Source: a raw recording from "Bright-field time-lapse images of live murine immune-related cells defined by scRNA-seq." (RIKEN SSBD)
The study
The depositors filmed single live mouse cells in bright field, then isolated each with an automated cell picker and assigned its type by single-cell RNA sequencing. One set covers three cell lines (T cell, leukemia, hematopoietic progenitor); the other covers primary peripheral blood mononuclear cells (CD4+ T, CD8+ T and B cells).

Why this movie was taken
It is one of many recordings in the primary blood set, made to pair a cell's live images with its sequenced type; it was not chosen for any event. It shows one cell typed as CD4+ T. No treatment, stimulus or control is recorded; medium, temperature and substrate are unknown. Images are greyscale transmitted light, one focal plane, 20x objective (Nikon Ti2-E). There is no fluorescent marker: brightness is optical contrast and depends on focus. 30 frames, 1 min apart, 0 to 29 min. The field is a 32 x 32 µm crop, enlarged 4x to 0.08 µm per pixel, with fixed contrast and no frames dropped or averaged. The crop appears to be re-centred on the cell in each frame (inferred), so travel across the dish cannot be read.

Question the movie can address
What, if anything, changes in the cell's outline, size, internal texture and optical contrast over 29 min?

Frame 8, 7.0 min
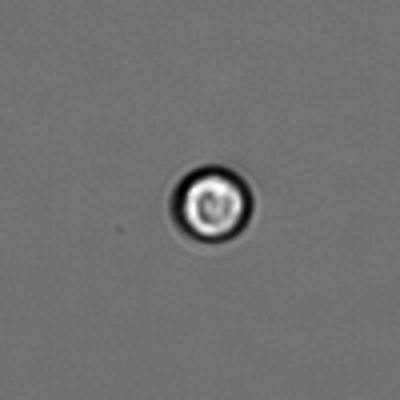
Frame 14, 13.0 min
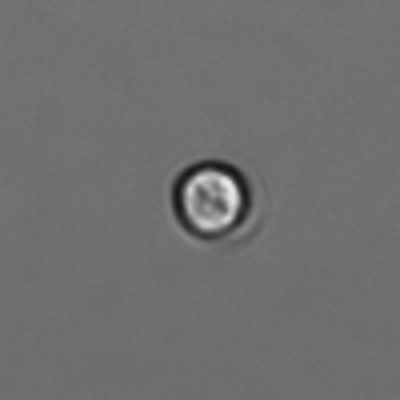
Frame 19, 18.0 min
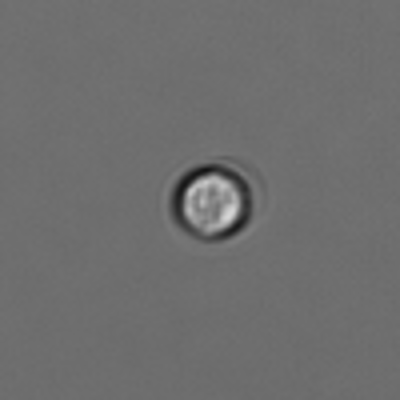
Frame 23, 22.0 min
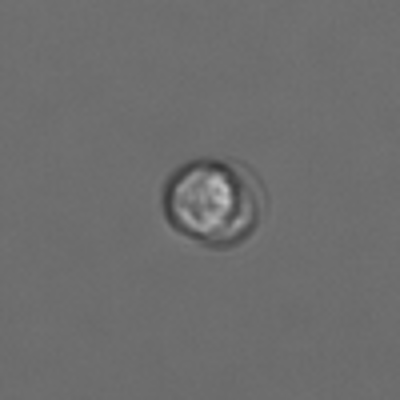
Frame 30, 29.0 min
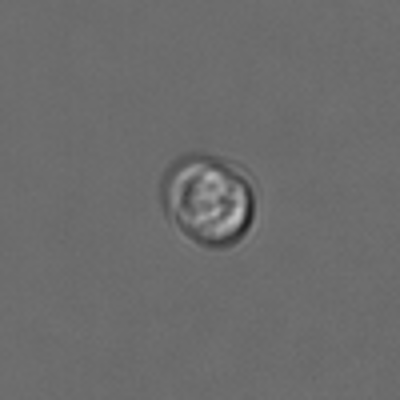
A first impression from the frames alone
The waist appears to pass from the protruding end to the opposite end within about three minutes. Seen: at 25 min a dark groove separates the main body from a smaller, textured lobe on the habitual flank. At 26 to 27 min a notch remains on one side and a pale shell lies behind the contents. At 28 min the smaller lobe and slight waist are at the opposite end of nearly the same long axis, and at 29 min this is a crescent behind a dark inner arc. The faint side arc keeps its place, which argues against in-plane turning. Known: moving lymphocytes can form constriction rings that the contents and nucleus pass through. Inference: this may be one contents-transfer step, with the old body becoming the rear, rather than two unrelated blebs. A cell with no recorded stimulus would then have briefly entered bleb-driven amoeboid behaviour. The nucleus is not labelled and travel is hidden by re-centring, so a second bleb or out-of-plane rolling remains possible.

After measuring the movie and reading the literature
Blood T cell briefly pinches into two lobes
In the last minutes of this recording one mouse blood T cell, while being carried along in a drift direction shared by all six filmed cells, twice looks pinched into two nearly equal halves, but the pictures cannot show that its contents moved from one half to the other.

The claim needs a waist that can be followed, contents seen to move, and rolling excluded. The first test failed, the second was uninformative, and the third cannot be settled in one focal plane without a nuclear label.

What is seen is one CD4+ T cell, round for ten minutes and then intermittently protrusive, that takes a two-lobed shape. Aspect ratio goes from 1.07 at 23 min to 1.40 at 25 min, back to 1.11 at 27 min, then to 1.33 and 1.28, a pattern that holds at four mask thresholds. Concavities on both flanks appear at 25 and 29 min only. The dark inner groove changes from the lower-right to the upper-left end. The lower-flank notch also changes side, by 1 to 2 um, but the upper-flank notch depends on the threshold. In between, the cell is nearly round with a one-sided notch and its axis has swung 20-30 degrees. By outline the two lobes are almost equal.

Travel, thought hidden by re-centring, can be recovered from the faint background. Shifts agree in all 28 triplets and match a separate speck in 8 of 8 intervals. The cell moves 13.9 um during the event, but it was already moving at 3.4 um/min while round, and all six cells, including one B cell, head down and to the right. I infer passive drift. Elongation does not predict speed once serial dependence is allowed for (p=0.14). A ring fixed to the dish is excluded. Tumbling is a serious rival: with no slip, 13.9 um allows about 215 degrees. The final lobe angle fits a simple roll poorly, and interior texture gives mixed evidence (for it in one movie, none pooled).

Two of five other movies, one CD4+ and one CD8+ T cell, show waisted shapes; two CD4+ cells and the B cell do not. None shows a lobe handed end to end.

Artefact: the crop is re-centred, enlarged fourfold and sampled once a minute. Re-centring cannot create two lobes, but it hid the travel; enlargement and falling contrast limit the groove and notch positions; the one-minute gaps could make two unrelated protrusions look like one passage.

The best account is repeated protrusion at more than one site in a drifting, perhaps tumbling lymphocyte; its cause is untested. The nearest report opened is PMC3995717, where cultured leukaemic lymphocytes round and elongate within 20 s; PMC12148041 shows belt-like travelling compression in fly cells. No source paper was found. A nuclear dye in 3D every few seconds would decide.

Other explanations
1. One protrusion carried end to end by out-of-plane rolling or tumbling, about 25%. FOR: 13.9 um in 3 min with radius about 3.7 um allows up to about 215 deg with no slip (calculated; slip unknown); rim darkness differs between ends (-20 upper-left, -55 to -60 lower-right, f28-30), suggesting different heights; in other3 interior texture matches better when slow (0.70) than fast (0.51), as rotation would predict (rho -0.34, p=0.07). AGAINST: a half-turn about an axis perpendicular to travel would put the lobe near +80 deg, not the observed +130; the side arc stays at upper right in f25-29; pooled texture does not fall with speed (rho -0.06, p=0.44), and in this movie slow intervals match no better (0.44, n=4, vs 0.52).
2. One active contents-transfer step through a constriction ring, about 12%. FOR: groove and lower-flank notch change side; the lobe at f26 lies roughly towards the travel. AGAINST: no waist at f28, nearly equal lobes, upper-flank notch depends on threshold, axis swings, no nuclear label. A ring fixed to the dish is excluded: the cell moves about 1.5 lengths.
3. Focus or other optical artefact alone, about 4%. FOR: contrast falls through the movie (minimum grey 0 early, about 50 late), which reveals inner detail, so the groove itself may depend on focus. AGAINST: outline AR rises, falls and rises again at four thresholds while contrast changes little.
4. Division or a second cell, about 1%. No second cell enters; area stays about 43-53 um2.

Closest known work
Nearest, PMC3995717 (opened, passages read): cultured CLL lymphocytes switch between round and irregular or elongated form in under 20 s, in a culture response distinct from chemokine-induced motility. Same: spontaneous rounding and elongation of lymphocytes. Differs: neoplastic B cells, random-walk movement on a surface. It implies that 1 min sampling can miss whole cycles.
PMC12148041 (opened, passages read): swimming Drosophila fat body cells; actin waves sometimes cause a belt-like compression travelling rearward. Same: belt-like narrowing, alternate elongation and rounding. Differs: insect cell, labelled actin, active random walk. It cites swimming human T cells (Aoun 2020), for which no evidence of propulsion by shape change was found.
PMC7028084 (opened, passages read): blebbing in primary T cells after partial Arp2/3 loss; a perturbation.
PMC12994749 (opened, passages read): model and gel tests of bleb-based T cell motility.
PMC9337749 (opened, passages read): bleb review.
PMC10557721 (opened, passages read): T cell septins; no matching observation in the passages.
Classical lymphocyte constriction-ring reports are recalled only and were not found. Left as new: only one more instance, in a sequenced mouse CD4+ cell, and the recovery of travel from the crops.

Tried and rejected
Tests the claim needs: continuous waist (run, failed at f28); contents followed (run, uninformative, because consecutive texture matches barely exceed unrelated pairs); nuclear label or 3D (cannot be run); travel in the dish frame (run, succeeded). Elongation-speed link: rejected after circular shift. Whole-cell threshold masks include fringes and blur the waist, so the dark rim was used. Rolling as main explanation: possible, but the angles fit poorly. Crawling as main cause of travel: rejected, because 6 of 6 cells share a direction. Registration agrees in only 19/28 (other4) and 15/28 (other8) triplets, so those speeds are approximate.

